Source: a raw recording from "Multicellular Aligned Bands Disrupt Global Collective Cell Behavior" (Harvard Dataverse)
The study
The authors confine primary pig aortic valve interstitial cells to microcontact-printed circular collagen islands, nominally 400 µm across, on polyacrylamide gels of about 20 kPa, and study how the cells behave as a group. The archive also holds separate series of islands imaged daily, untreated or calcium-depleted with EDTA.

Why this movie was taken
It is one of several time-lapses following single islands for about a day. This island is untreated; no stimulus is recorded, culture age at the start is unknown, and the cell type is inferred from the paper. Grey is phase contrast. Red, where present, is the authors' overlay, inferred to be propidium iodide (dead-cell nuclei), reportedly applied at the start; its brightness is uncalibrated and changes across the whole experiment, so fading does not show recovery or clearance. Single panel, 50 frames, no printed clock or scale; about 30 min per frame (about 24.5 h in all) and about 1 µm per pixel are inferred. The crop follows the island, so whole-field shifts may not be real motion; any black margins lie outside the camera field. Abrupt whole-frame focus or shading changes are artefacts. Grey was divided by each frame's median.

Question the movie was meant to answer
How do the cells' arrangement, shape and movement, and the island's outline, change or stay the same over about a day, and where and when is red signal seen?

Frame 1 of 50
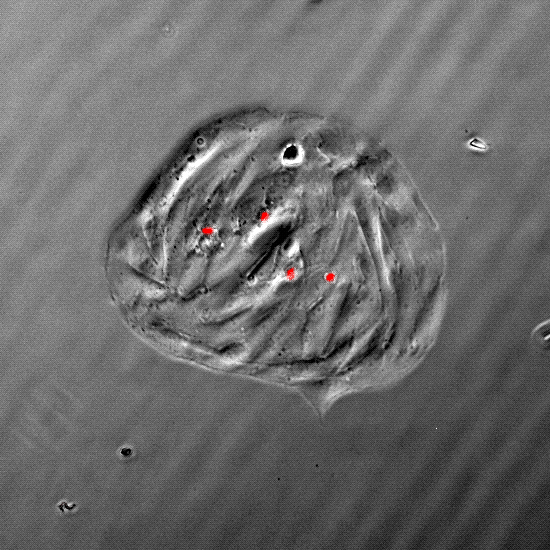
Valve interstitial cells are the fibroblast-like cells that maintain the aortic leaflet's matrix. When activated they assemble actomyosin stress fibres, pull on collagen through integrin adhesions and on each other through cadherin junctions. Here a printed collagen island on a compliant gel lets them adhere, while the surrounding bare gel should hold them in, so tension must be balanced between neighbours and at the island's rim. The movie asks whether such a confined, untreated group keeps its order, shape and viability over about a day.

At the start the cells already form a crowded, apparently continuous sheet. Spindle-shaped cells lie side by side in oblique bundles through the interior, whereas those along the lower and upper-left margins bend to follow the boundary, as elongated cells commonly do under confinement. The edge is mostly smooth, with thin, spread lamellae on one flank, but a pointed tab reaches outward from the lower margin, probably held by a local adhesion beyond the pattern. Four propidium iodide spots, inferred to mark nuclei of cells with failed membranes, lie in the interior rather than at the rim; one sits beside granular debris. A rounded, refractile body near the top could be a dividing, detaching or dying cell, and one frame cannot say which.

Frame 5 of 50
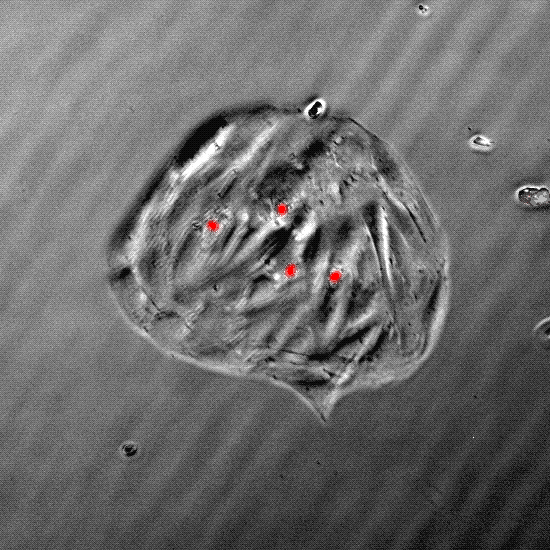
Over about two hours the cells rearrange within the sheet while the island holds its outline. They stay joined and confined by the collagen pattern: the broad central bundle gives way to narrower bands, and a steeper bundle becomes prominent beside the rightmost dead nucleus. The pointed tab stays anchored, but its flanks now sweep into smooth concave arcs, as expected when contractile cells pull on a margin fixed at one point. The upper-left rim looks thicker, perhaps from cells bunching there, though a focus change could exaggerate this.

The same four propidium iodide-marked nuclei persist, with no new ones visible. Three barely move relative to the island, whereas the upper central one shifts about 17 µm, probably carried by living neighbours, since a dead cell cannot crawl.

The rounded body left its first position within half an hour. A similar one then sits just off the island and, half an hour later, at the rim. It was probably loosely attached or floating, although the frames cannot prove it is the same body; no daughter pair was seen.

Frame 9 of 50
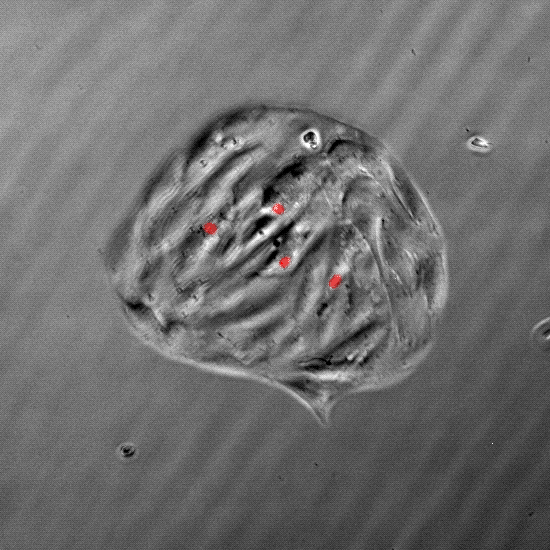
The sheet keeps flowing slowly inside a boundary that barely changes. Living cells slide along one another in bands: below centre, the bands now curve toward the upper right, and the steep bundle on the right has softened into a bowed arc. Dead nuclei serve as passive tracers. The lower central one drifts about 12 µm toward the upper rim while its neighbour, the rightmost, stays within a few micrometres of its place, which suggests shear between adjacent bands. The other two also shift by no more than about 5 µm, so the flow is local rather than a rotation of the island. No new propidium iodide nucleus appears.

The rounded body moves from the rim about 30 µm inward over two hours and stays unstained. This gradual path makes free floating less likely than I suggested; it is probably loosely attached and carried by the cells, or crawling over them.

The thick upper-left rim resolves into parallel bands. Cells may have spread inward, though lower contrast contributes. The tab stays anchored, so its adhesion still bears the rim's pull.

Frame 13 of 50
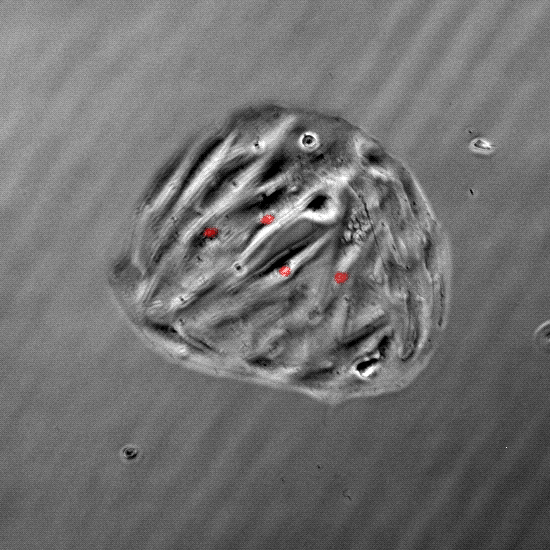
The island's outward tab has collapsed, apparently because a cell beside its base rounded up rather than because its tip tore free. The tab began to shorten about an hour ago, then lost most of its length within a single half hour, leaving a nearly smooth, convex lower margin. A thin, faint thread still runs from that margin to the old tip, so some adhesion there survives. In the same half hour, a dark, elongated cell just inside the nearby rim became a refractile, unstained round body, which is now more lobed. Cells entering mitosis commonly round up while thin retraction fibres keep their old adhesions [PMC7614879], which fits both changes; simple contraction or the start of death would look similar, and the frames do not prove that the thread belongs to this cell.

The sheet also remodels inside. Bundles at upper left sharpen, and one central band thickens into a ridge with a rounded end, probably a bulging cell, though a gap is possible. A growing cluster of vesicle-like bodies above the rightmost dead nucleus suggests vacuolation or blebbing.

Propidium iodide still marks only four nuclei. The lower central one gives back about 9 µm of its earlier drift, and the upper central one moves about 15 µm obliquely away from the upper right, so local shear is back-and-forth rather than steady streaming.

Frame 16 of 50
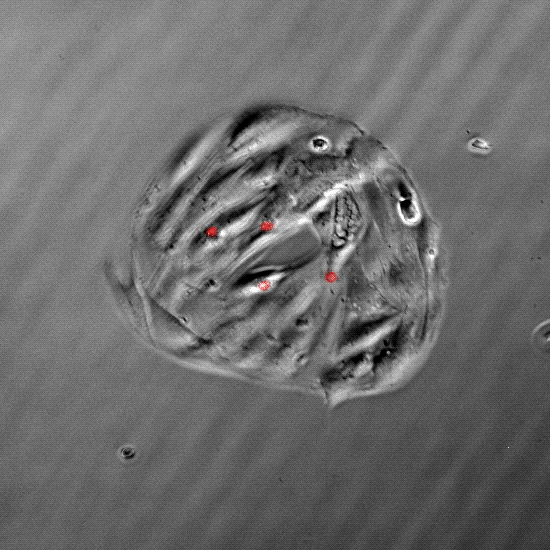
The crowded sheet is probably still proliferating. The rounded end of the central ridge becomes two adjoining dark bodies within half an hour, then flattens back into the sheet. A cell just above it follows the same sequence half an hour later, and a third paired body now sits near the right rim. Round, pair, re-spread at this pace, without propidium iodide, fits mitotic rounding and cytokinesis, though daughter nuclei are not resolved. The ridge's "bulge" was therefore probably a dividing cell, and the lobed body seen near the lower rim, gone within half an hour, may have been another.

A short point now re-emerges from the lower margin between freshly concave flanks, just where the thin thread still reaches out to the old tip. Cells commonly re-spread along such retraction fibres after dividing [PMC7614879], so the surviving adhesion is probably guiding the tab's return.

The vesicle cluster elongates and enlarges. Below the ridge a smooth, lens-shaped area widens, either a flat cell or an opening gap. The lower central dead nucleus shifts about 20 µm along its bundle, mostly in the last half hour. No new dead nucleus appears.

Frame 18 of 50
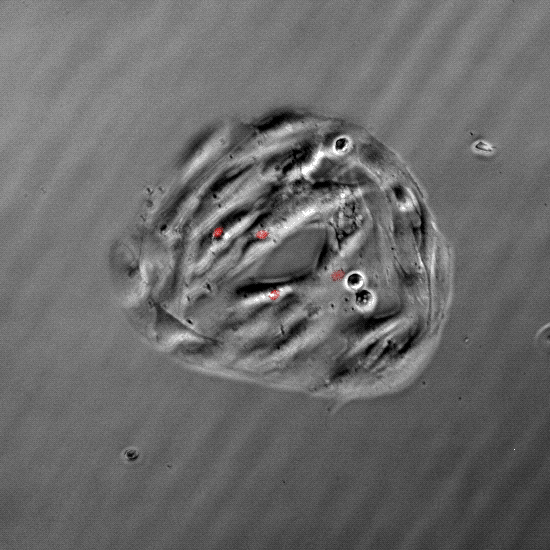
The sheet appears to be tearing open inside while its outline still holds. The lens-shaped area broadens in both half-hour steps into an angular window, featureless like the bare gel and bordered by taut cells, which now favours a gap over the flat cell I allowed. Neighbours pulling in opposite directions on weakened junctions or adhesions would open it this way. The lower central dead nucleus moves about 15 µm away with the lower border, supporting separation there. A smaller, smooth triangular area near the top could be a second gap or a thin cell.

Division probably continues too. The pair at the right rim flattens within half an hour, as in earlier events. Beside the rightmost dead nucleus, one cell rounds, then is replaced by two similar-sized spheres, consistent with cytokinesis, although the granular contents of one leave death possible. Propidium iodide still marks only the original four nuclei.

At the left rim, a thin spike gives way to a broader, rounded lamella, while the lower tab thins to a curved thread.

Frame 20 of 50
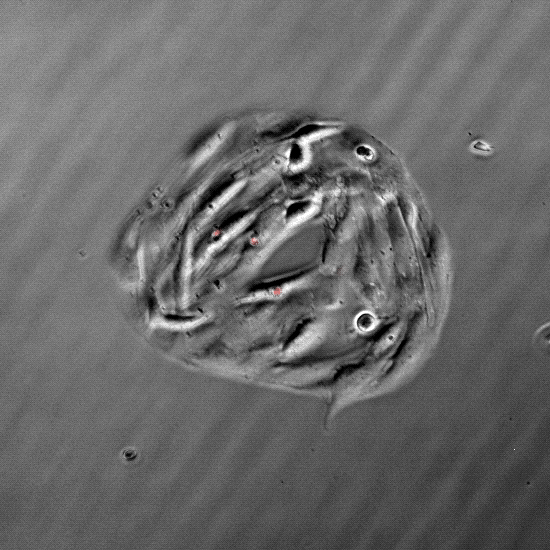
The tear has stalled, with pull and resistance apparently near balance across it. The central window keeps roughly the same size and stays smooth over the hour, so it still looks like a gap, held open by the taut cells along its edges. The triangular area near the top is lost as granular sheet covers it, so it was either a thin cell or a short-lived opening.

Division probably continues: at lower left a cell rounds into a two-lobed body, then flattens into an elongated cell within half an hour. The sphere pair is less convincing now. One sphere flattens, while the granular one shrinks; a smooth sphere then sits about 30 µm away, perhaps the same body or a newly rounded cell.

The vesicle cluster swells, then collapses into wrinkled remnants, as if a damaged cell ruptured or was absorbed. Propidium iodide marks no new nucleus, but early dye may miss late deaths. The rightmost mark nearly fades, which does not show clearance.

The lower tab thickens and lengthens by about 15 µm along its thread toward the old tip, suggesting renewed spreading from an adhesion that never let go.

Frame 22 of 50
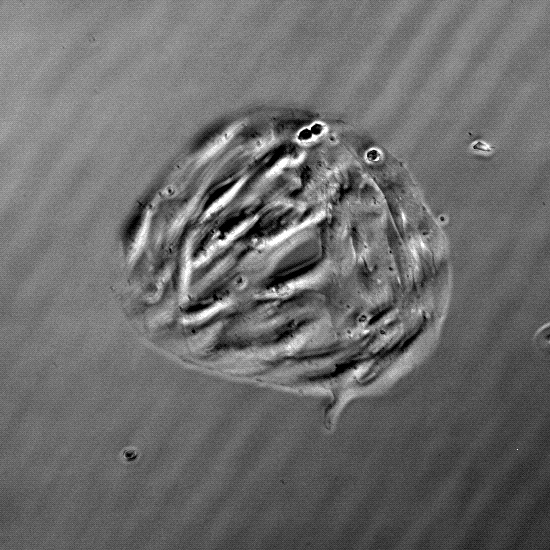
The gap is now beginning to close. A thin, smooth sheet spreads over its upper-left part while the opposite edges stay nearly in place, so the window loses perhaps half its area, mostly in the last half hour. This looks like a lamella crawling onto exposed collagen, although stretching of the bordering cell could contribute.

Division also continues. Near the upper rim, a dark elongated cell rounds and then becomes two touching, similar-sized bodies, the clearest cytokinesis-like sequence so far. Just above the gap, another compact cell becomes a pair and then flattens, which may have helped re-cover the area. The smooth sphere at lower right becomes a beaded rod, then only small bodies remain; it could have divided and re-spread, or blebbed and fragmented.

The left flank draws in by about 20 µm, while the tab's tip broadens. Propidium iodide fades until no mark is visible, yet granular remnants persist at the former sites, so the dead material has not evidently been cleared.

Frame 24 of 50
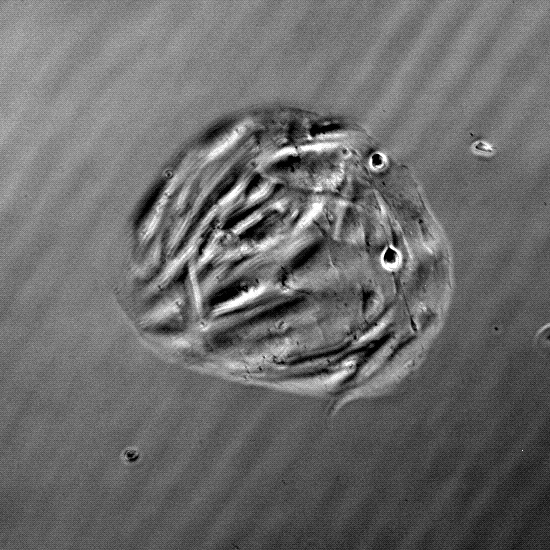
The sheet has probably resealed its internal gap. The thin lamella keeps narrowing the window in the first half hour, and by the next its angular far border is gone, leaving a dark streak beside a broad, smooth area. Fine lines and granules there suggest very flat cells, likely spreading over exposed collagen, though phase contrast cannot exclude a thin opening.

Division looks increasingly convincing. The pair at the upper rim flattens into an elongated band within half an hour, supporting re-spreading after cytokinesis. A spindle cell at upper left becomes a two-lobed body, then merges back into narrow bundles half an hour later. Along the right side, a long cell first thickens, then gathers into a round body still tethered by thin processes at both ends. This fits mitotic rounding, with the tethers keeping its old footprint, but contraction before death is possible.

The left flank stays drawn in. The tab's body withdraws about 15 µm, while a thin thread still reaches the old tip, so the cell has pulled back along its anchor without releasing it. No propidium iodide signal is visible.

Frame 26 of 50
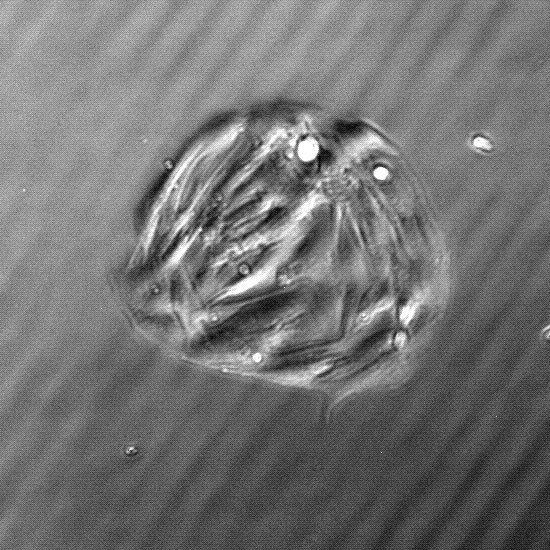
Cell rounding remains frequent, though not every event looks like division. At upper left, a cell becomes two touching, similar-sized bodies, then merges into the bundles within half an hour, again fitting cytokinesis and re-spreading. Near the top, the long band gathers into one large round cell with small blebs beside it and stays rounded for the hour's second half. It could be in mitosis or dying; its brighter look and that of other rounded bodies now is mostly a focus change.

The tethered cell is gone. About 65 µm away, near its lower tether's end, an unequal doublet appears and then separates into two bodies about 40 µm apart. The cell body may have recoiled along that process and divided, but a different cell or fragmentation fits too.

Straight processes now fan from a granular patch toward the former gap, probably following tension. An angular border returns beside the smooth area, so my resealing claim is less secure. No propidium iodide signal is visible.

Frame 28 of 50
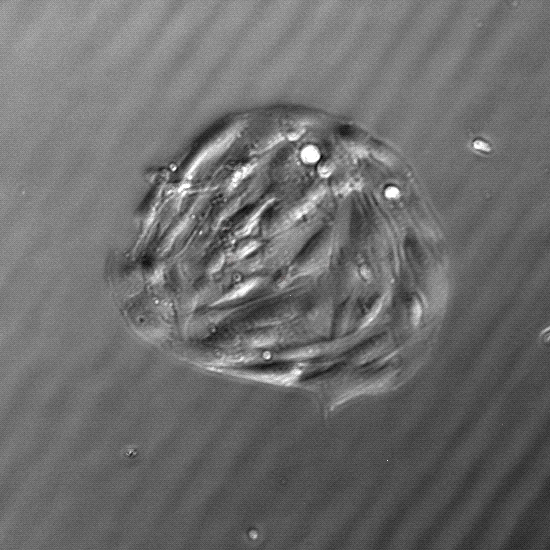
The upper-left sheet is losing its smooth, aligned order, and one cell there may be failing. Within half an hour, irregular granular material straddles the rim, reaching about 50 µm onto bare gel; by the next it has drawn back, leaving a thin tether that runs inward across the bundles. A cell squeezed out and partly retracting would fit, but a clump of debris landing and being pulled in is equally possible. Nearby, long bundles break into short, plump segments that persist, suggesting cells that have contracted or partly released their adhesions.

The doublet at lower right now looks more like division: one body flattens out of sight and the other later becomes a slender lens, fitting daughters that re-spread at different times. By contrast, the large round cell near the top has stayed undivided for at least an hour, so mitotic delay or death becomes likelier.

The tab holds, and the angular border beside the former gap remains, so closure is still unproven. No clear propidium iodide signal is visible.

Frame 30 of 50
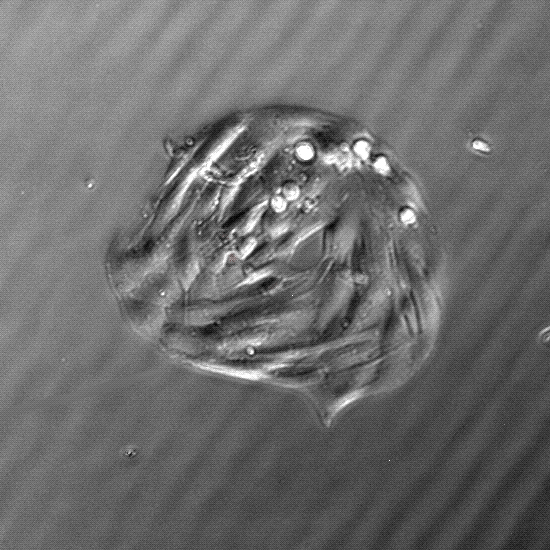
Cell rounding now intensifies across the upper part of the island, and the sheet seems to be losing hold locally. Along the upper-right rim, two cells first swell into smooth ovals, then half an hour later two bright round bodies sit there beside blebby, granular material. They could be rounding for mitosis, but the blebs make detachment or death at least as likely. Just inside, a plump, ruffled cell gives way to two touching, similar-sized spheres, which fits cytokinesis, although a granular clump alongside leaves fragmentation possible. The large round cell near the top remains undivided after about two hours, further favouring arrest or death.

Near the former gap, a smooth, sharply bordered window about 50 µm across appears in the last half hour, probably newly exposed substrate between taut cells; my earlier claim of resealing was at best temporary.

Upper-left bundles straighten again, so their disorder was partly reversible. The tab lengthens slightly between concave flanks, so its anchor still carries load. A barely visible propidium iodide mark lies among the plump cells left of centre. It sits where the original upper central dead nucleus was drifting, so it is most likely that nucleus faintly visible again rather than a new death.

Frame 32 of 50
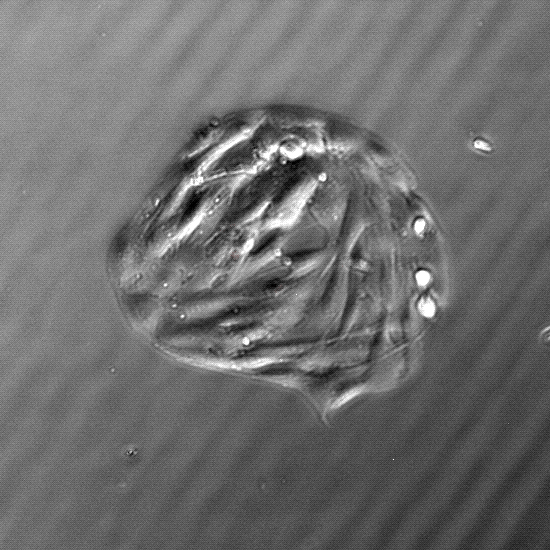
The internal gap opens and partly re-covers within an hour, so pulling and spreading are competing at its edge. The window first nearly doubles in width under a thick, arched upper border; half an hour later a thin, smooth sheet with fine edges has advanced over its upper-right part. This fits recoil of bordering cells, then a lamella re-spreading over exposed collagen.

Division gains good support at the right rim: a large rounded cell appears among spindle cells, then is replaced by two similar-sized bodies in contact. The earlier sphere pair vanishes into elongated sheet, consistent with daughters re-spreading, and the upper-right rim has largely flattened, so local detachment there was less widespread than I suggested. The long-rounded cell near the top becomes a less refractile oval with internal structure, without clear daughters; partial re-spreading or death both fit. The granular tether running toward it straightens, probably under tension.

The tab thins to a bent tip. The faint propidium iodide mark left of centre persists, still too weak to date a death.

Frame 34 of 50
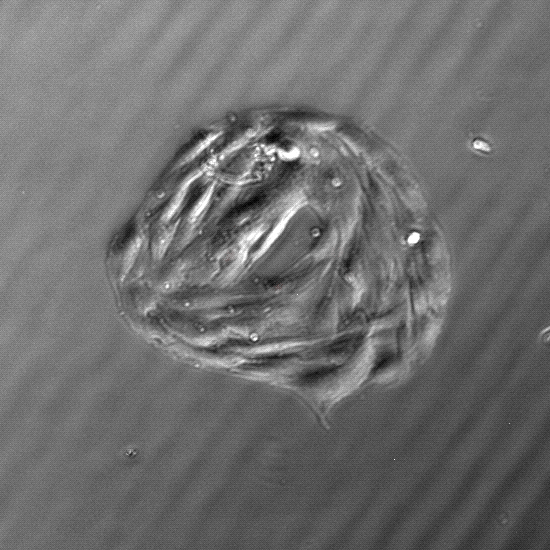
The internal gap is now winning against the cells spreading into it. Over the hour it lengthens along the bundle direction to roughly 90 µm, about its size at the earlier opening, and its upper-left border changes from a thick arch into a nearly straight, dense band. This fits a cell cord shortening or pulled taut while neighbours retract, so the re-covering lamella I described gave only brief cover.

At the right rim, the touching pair re-spreads one after the other: the lower body flattens in the first half hour, the upper in the next. This strengthens the case for division there, while a third rounded cell nearby stays round.

The granular tether bows into an arc in the last half hour as its outer end shifts inward, so its tension has probably dropped. The long-rounded cell beside it still shows no daughters.

A second faint propidium iodide mark lies in a granular patch below the gap, within about 10 µm of where the original lower central dead nucleus was last seen. It is most likely that nucleus made visible again rather than a new death. The rim and tab hold.

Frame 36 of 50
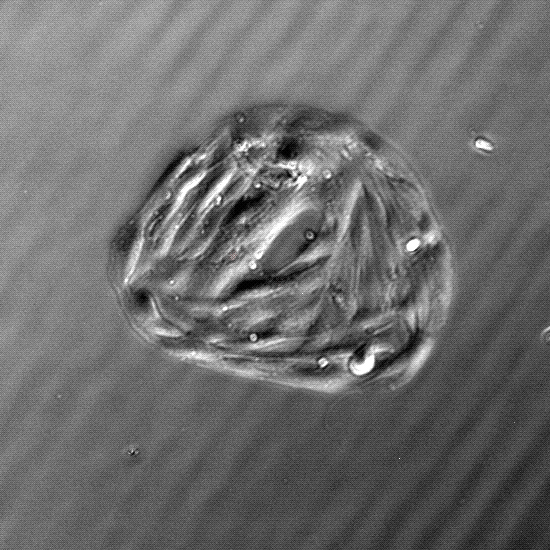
The island's tab has collapsed again, but its outer anchor has probably survived. The tab still holds, and even broadens, through the first half hour. In the next it disappears, leaving a smooth lower margin with no concave flanks. A large refractile round body now sits just inside that rim, while a faint, slack thread still curves out over the gel to the old tip. As at the earlier collapse, a cell beside the tab's base has rounded and left a retraction fibre behind, which fits mitotic entry; recoil of a contracted or dying cell would look similar.

The gap's angular upper end rounds off, then the opening becomes somewhat shorter and narrower. Its smooth curved border suggests continuous tension in the bordering cells; this is partial narrowing, not closure.

Near the top, the long-rounded cell breaks up into granular material and the bowed tether loses its continuous arc. No daughters appear, so death is more likely than delayed mitosis, although it lacks propidium iodide and the dye may be depleted. Bundles now fan from a point near the upper-right rim, and others converge on a new pucker at the left rim, suggesting redistributed tension. The faint left-of-centre propidium iodide mark persists; the one below the gap is no longer visible.

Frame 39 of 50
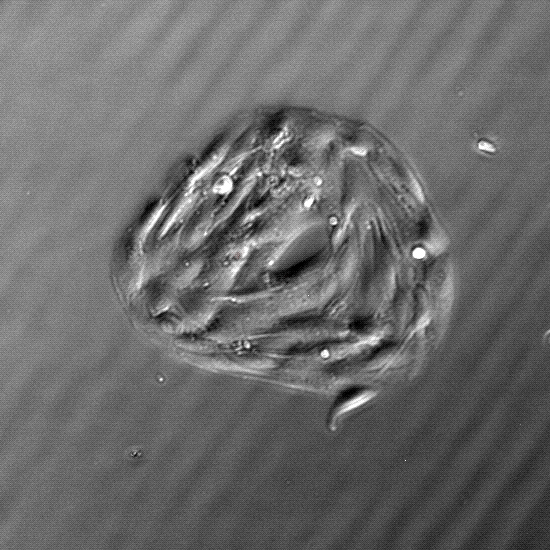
A cell re-spreads outward over the tab's old footprint, so confinement there is leaky. The large round body inside the lower rim becomes two bright lobes within half an hour, while the thread to the old tip persists. By the next, a lens-shaped cell lies at the edge with its thin tail leading along the thread, and a second bright lobe stays inside the sheet; in the last half hour the outer cell thickens and swings almost wholly outside the rim, its tip back at the old anchor, as the inner lobe flattens. This fits division, with one daughter returning along a retraction fibre to its mother's adhesion site, as described in other adherent cells [PMC7614879]. Daughter nuclei are not resolved, and crowding could help to squeeze the cell out.

The gap persists. Its lower border becomes a darker, bowed edge, while a small sphere on the opposite edge is carried about 40 µm away. The fan's apex retreats from the upper-right rim and its bundles arc, and the left pucker loosens, so tension is redistributing.

At upper left, a spindle cell buckles into an S, then rounds within half an hour: mitotic entry or contraction before death. The faint propidium iodide mark persists, with no clear new one.

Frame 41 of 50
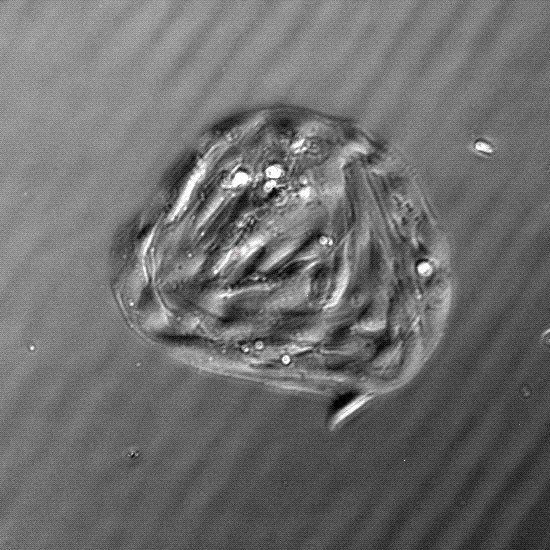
The sheet is covering its internal gap again, and faster than it narrowed before. In the first half hour the smooth window shrinks to a dark slot as a pale, flat margin advances from its upper-left side; by the next, spindle cells streak across the site. This fits a lamella spreading over collagen and bundles then realigning behind it, but earlier covers failed, and very thin openings could be missed.

The cell that rounded at upper left stays spherical for half an hour, then turns lobed and irregular with fragments alongside. No clear daughters appear, so death now looks likelier than mitosis. A second bright round cell appears beside granular debris near the top and keeps smaller spheres beside it, which could be blebs.

Tension shifts rather than dissipating: bundles pinch at a point inside the left rim, and the fan again reaches the upper-right rim. The cell outside the lower margin straightens into a taut spindle with its tip in place, so its outer adhesion holds. The faint propidium iodide mark persists.

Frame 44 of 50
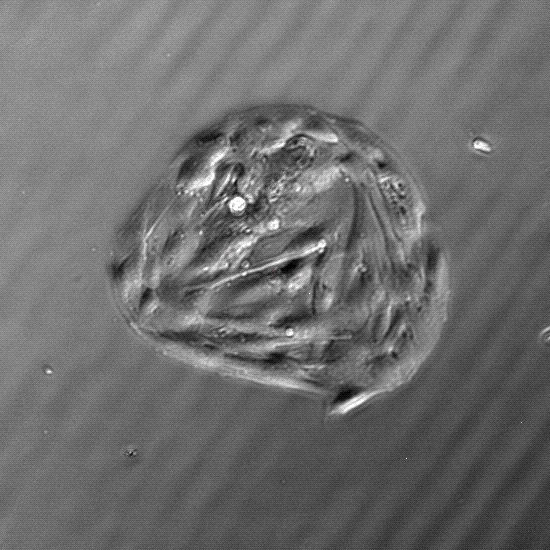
The confined sheet keeps turning over and pulling on itself. At the pinch inside the left rim, a cell rounds within half an hour, becomes two touching bodies in the next, then loses its refractile brightness by the last. This fits mitosis, cytokinesis and the start of daughter re-spreading. The round cell at the right rim dulls to an oval, then flattens out of sight without a visible pair, so re-spreading is clear but division is not; the rim beside it is now notched.

A straight cord, about 130 µm long, forms across the centre and ends at two small spheres. It is probably a cell process or several cells pulled taut. A smooth, lens-shaped area beside it could be a flat cell or a new opening, so lasting closure is unproven.

The bright bodies near the top reduce to one sphere among scattered granules, favouring death there, while an upper-left spindle shortens. The outer cell's body finally draws in about 13 µm, but a thin thread still marks its old tip, so it has pulled back without clearly releasing its anchor. The earlier propidium iodide mark fades, and a barely visible one near the cord lies close to the last clear position of the original lower central dead nucleus, so it probably does not mark a new death.

